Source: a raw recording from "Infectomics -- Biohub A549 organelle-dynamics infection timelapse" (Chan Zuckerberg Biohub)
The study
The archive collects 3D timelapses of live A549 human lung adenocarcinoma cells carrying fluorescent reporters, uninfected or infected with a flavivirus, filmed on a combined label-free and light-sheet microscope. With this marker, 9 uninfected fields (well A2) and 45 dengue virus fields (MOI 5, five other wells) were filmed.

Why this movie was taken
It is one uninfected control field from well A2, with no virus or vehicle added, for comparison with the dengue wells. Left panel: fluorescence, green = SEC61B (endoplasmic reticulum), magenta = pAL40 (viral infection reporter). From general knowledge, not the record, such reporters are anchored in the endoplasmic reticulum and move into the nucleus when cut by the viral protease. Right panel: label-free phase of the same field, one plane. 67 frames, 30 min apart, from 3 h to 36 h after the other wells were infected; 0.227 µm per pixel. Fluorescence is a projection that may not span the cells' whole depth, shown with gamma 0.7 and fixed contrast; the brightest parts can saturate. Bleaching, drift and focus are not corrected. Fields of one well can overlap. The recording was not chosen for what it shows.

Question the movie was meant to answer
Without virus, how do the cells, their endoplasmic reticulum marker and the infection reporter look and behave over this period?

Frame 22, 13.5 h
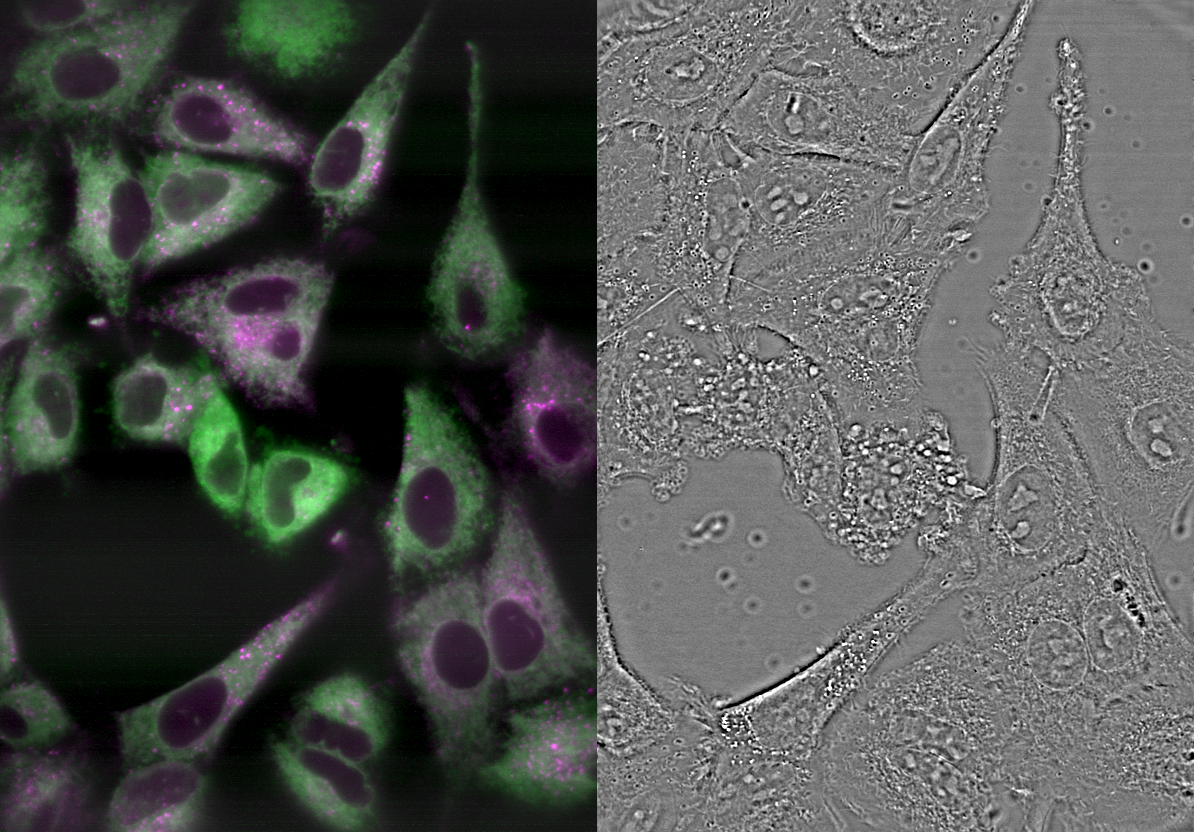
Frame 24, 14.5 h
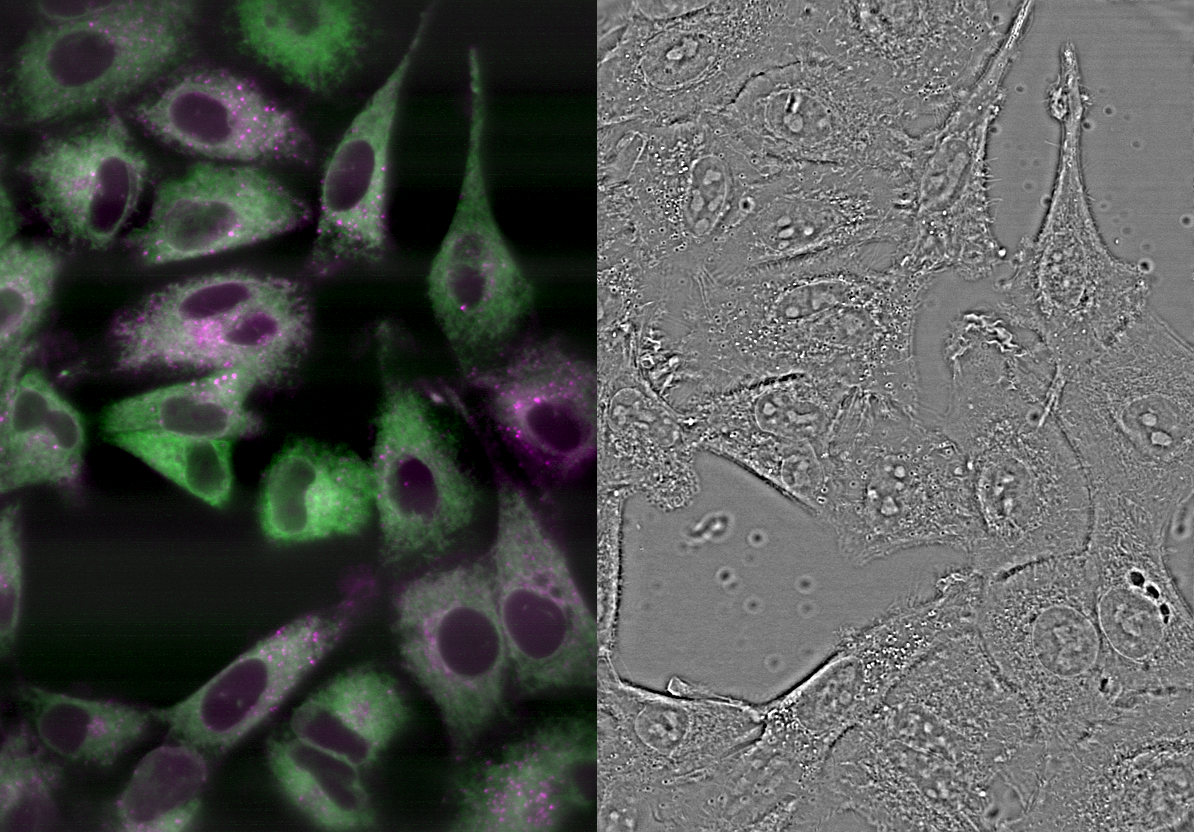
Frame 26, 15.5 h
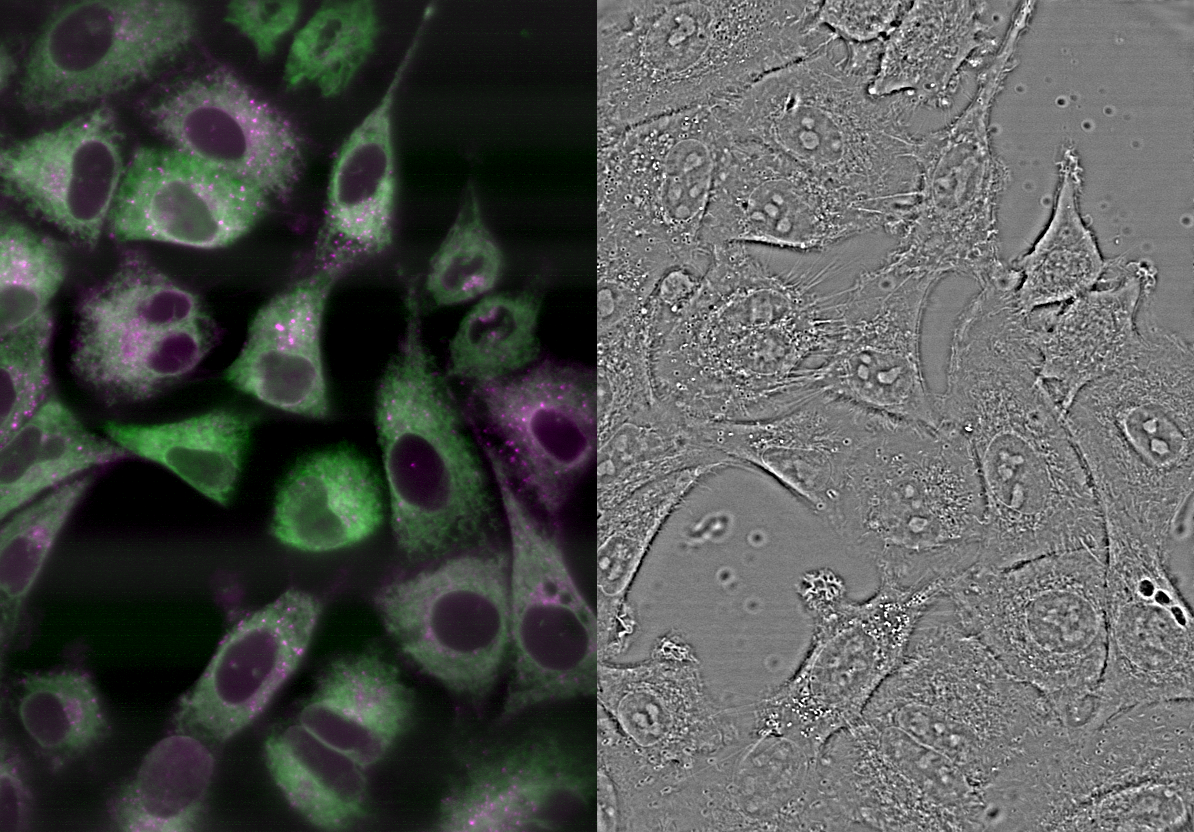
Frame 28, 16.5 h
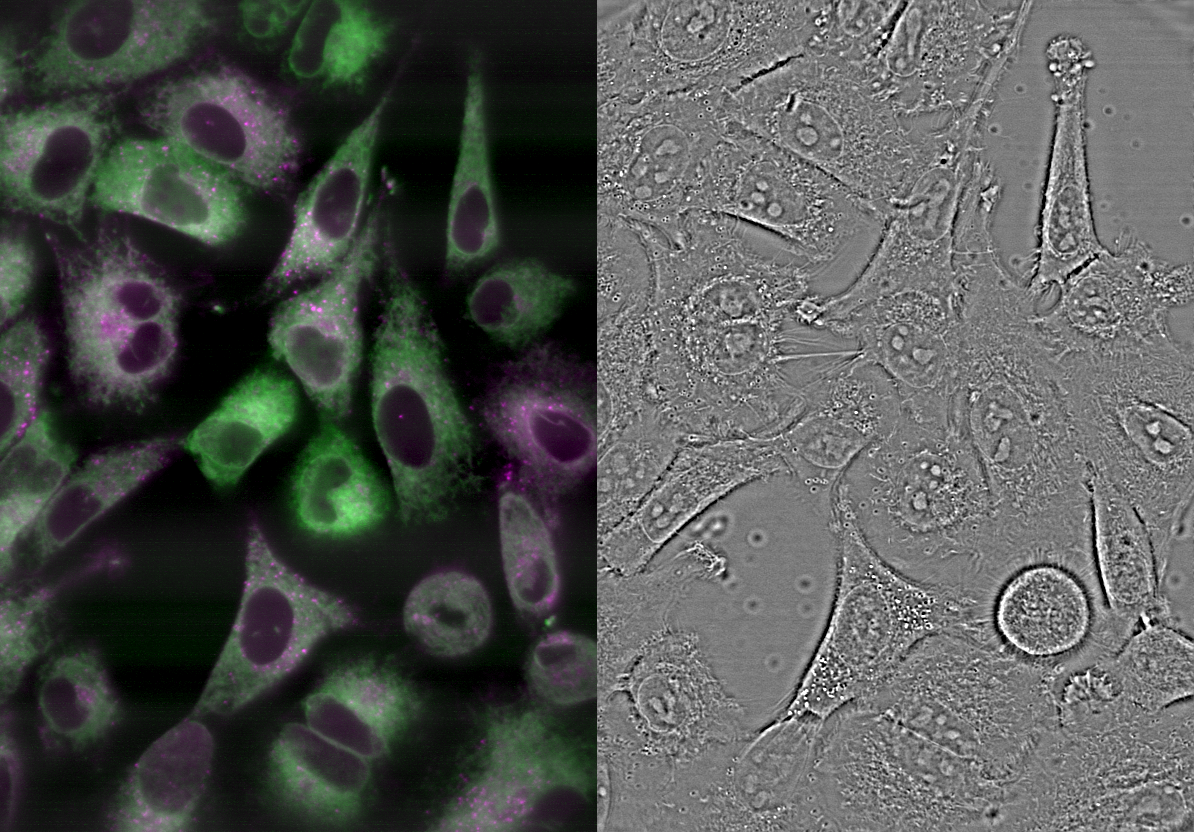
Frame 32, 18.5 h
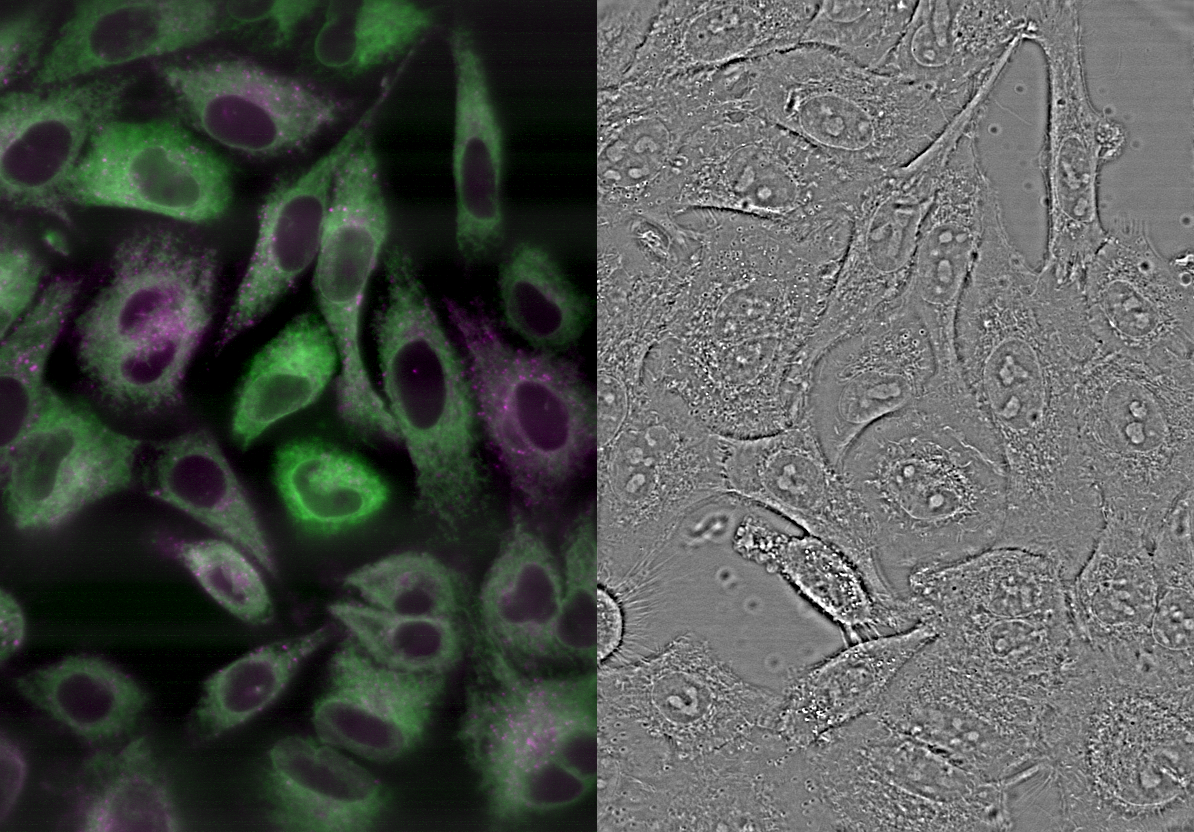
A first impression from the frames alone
Sisters with very different histories divide again in the same sampling window. Seen: the lobed cell's daughters appear at 13 h. One receives most of the enlarged pAL40 puncta, squeezes between neighbours and loses its tail by 20.5 h. The other keeps a folded nucleus and stays near the gap. Followed through the close-ups, these appear to be the two cells that are flat at 33 h and separated daughters at 34 h, giving cycles of about 20-21 h each. Established: sister cells often have correlated cycle times. Inference: inherited timing outlasts unequal puncta, different crowding and loss of a cell fragment. Tail loss did not stop the cell from completing its cycle. Tracking by eye between sampled frames carries some identity risk.

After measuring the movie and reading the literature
Two sister cells divide again together
Two sister lung cancer cells, one of which got most of the brightest reporter specks and later lost a piece of its tail, divided again in the same half hour after 21 hours; this same-half-hour match was seen in 2 of 6 sister pairs followed (the others differed by 1 to 4.5 hours), so it is an ordinary close case of the known likeness of sister cells.

What is untested comes first. The claim that inherited timing outlasts unequal puncta, crowding and loss of a fragment needs many sister pairs graded for each factor. I could measure six complete pairs for timing and puncta, one for tail loss and none for crowding. Without the reported pair, the sister correlation here is 0.38 with p = 0.17, and 0.43 with p = 0.16 within the one field with several pairs.

The event itself is real. The lobed cell beside the bright pair is in mitosis at 12.5 h and has two daughters at 13.0 h. I followed both through every frame. The left keeps a folded nucleus near the left edge; the right moves between neighbours, stretches, and sheds a thin trailing piece at 20.5 h. Both are flat at 33.0 h, rounded at 33.5 h and split at 34.0 h, in phase and in fluorescence. Each cycle is 21.0 h, so the identity doubt is removed and projection cannot explain the timing.

The sisters began unequally. At 13.0 h the right held about 71-80% of the punctate pAL40 excess and about 90% or more of the brightest part, though counts were similar and some pixels saturate. The shed piece, about 15-24 µm², carried very roughly a tenth of the visible ER signal. The cell still divided 13 h later: tail loss did not block the cycle in this one cell.

Same-frame division occurred in 2 of 6 complete pairs in this well; the others differ by about 1, 1.5, about 2 and 4.5 h, and a seventh by at least about 2 h. With all six, mean sister difference is 1.5 h against 3.1 h for non-sisters, correlation 0.65, p = 0.04. Non-sisters also coincide: two cells from different mothers show daughters at frame 57, and 13% of non-sister cycle comparisons agree within 0.5 h. Puncta share shows no clear relation to sister difference: the pairs with shares of 0.80, 0.80 and 0.90 differ by 0, 0 and 4.5 h. All tracking is by eye, in one well, limited to cycles ending before 36 h.

The record has no paper and is silent on lineages. Sister similarity is well established: correlation 0.73 in colon cancer cells (PMC6299096), 0.85 in leukaemia cells with mean sister difference 2.3 h (PMC6303304), and general across cell types (PMC7018508). Only an anecdote about one fragment-losing cell is left as new.

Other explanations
1. Chance coincidence within a narrow cycle spread, about 25%. For: 13% of 60 non-sister comparisons agree within 0.5 h, 16% of 55 in an earlier set that leaves this pair out. Two cells from different mothers in this movie (born frames 9 and 10) both show daughters at frame 57, about 24 and 23.5 h. In A_2_002001 two neighbours that are not sisters divide together at frame 63 while the true sister of one stays undivided to frame 67. Against: sister differences are on average half those of non-sisters, though not significantly so without this pair.
2. Shared local environment or common trigger, about 4%. For: divisions cluster in time, and another cell lying between the sisters divides about 1 h later (frames 65-66). Against: the sisters were about 100 µm apart, and no other cell in the field visibly rounds at frame 62.
3. Identity swap, about 1%. Against: every frame followed, distinctive nuclei and brightness.
4. Puncta or tail loss really changes timing but effects cancel: not excluded. Puncta share was measured in all six pairs: share of the richer daughter (threshold 0.1) 0.80, 0.80, 0.64, 0.62, 0.54, 0.90 for differences 0, 0, 1, 2, 1.5, 4.5 h. No clear trend: the two same-frame pairs are unequal in puncta, but so is the pair with the largest difference (few puncta in total).

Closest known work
Nearest opened: PMC6299096 (passages): untreated colon cancer cells, sister intermitotic time correlation 0.73 over 80 pairs; similarity of fates not explained by proximity. Same phenomenon; different line, far larger sample, no reporter puncta or tail loss. What is left as new is only the single anecdote that a sister with most of the bright puncta, which later lost a fragment, kept time with the other.
- PMC6303304 (passages): leukaemia cells in micro-trenches, sister correlation 0.85, mean sister difference 2.3 h, cycle 19.7 ± 2.6 h. Same measure, similar spread, different cells.
- PMC7018508 (passages): sister cycle lengths similar across many cell types; extends to cousins, tests spatial trends, warns of censoring bias.
- PMC6039982 (passages): A549 tracking; pedigree trees tend to be symmetric, control doubling time 19 h. Same line; toxin treated; passages read give no untreated sister cycle correlation.
- PMC1750924 (abstract only): cells with aggresomes divide normally and pass the aggregate to one daughter. Resembles the unequal puncta, whose identity here is unknown.
- PMC8836802 (abstract only): unequal lysosome inheritance in human neural stem cells; a resemblance only.

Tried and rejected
- Identity swap: rejected after frame-by-frame zooms.
- Duplicate frames: none, mean intensity steady.
- Same cells in other fields: no clear overlap found.
- Puncta counts as the measure of imbalance: nearly equal, so summed excess at several thresholds was used.
- First fragment measurement was clipped by its box and replaced.
- Puncta share as a predictor of sister difference: no clear trend in 6 pairs; one pair's boxes overlap slightly.
- My earlier draft gave the sisters' final separation as about 80 µm; about 100 µm is the corrected estimate.
- Other pairs in the main movie: unusable because a daughter left view, the daughters came together as a binucleate-looking cell, or (the bright pair) no clear division by the end, about 26 h.
- Not run: automated tracking, the four unlisted uninfected fields, tail loss in other pairs, crowding measures.

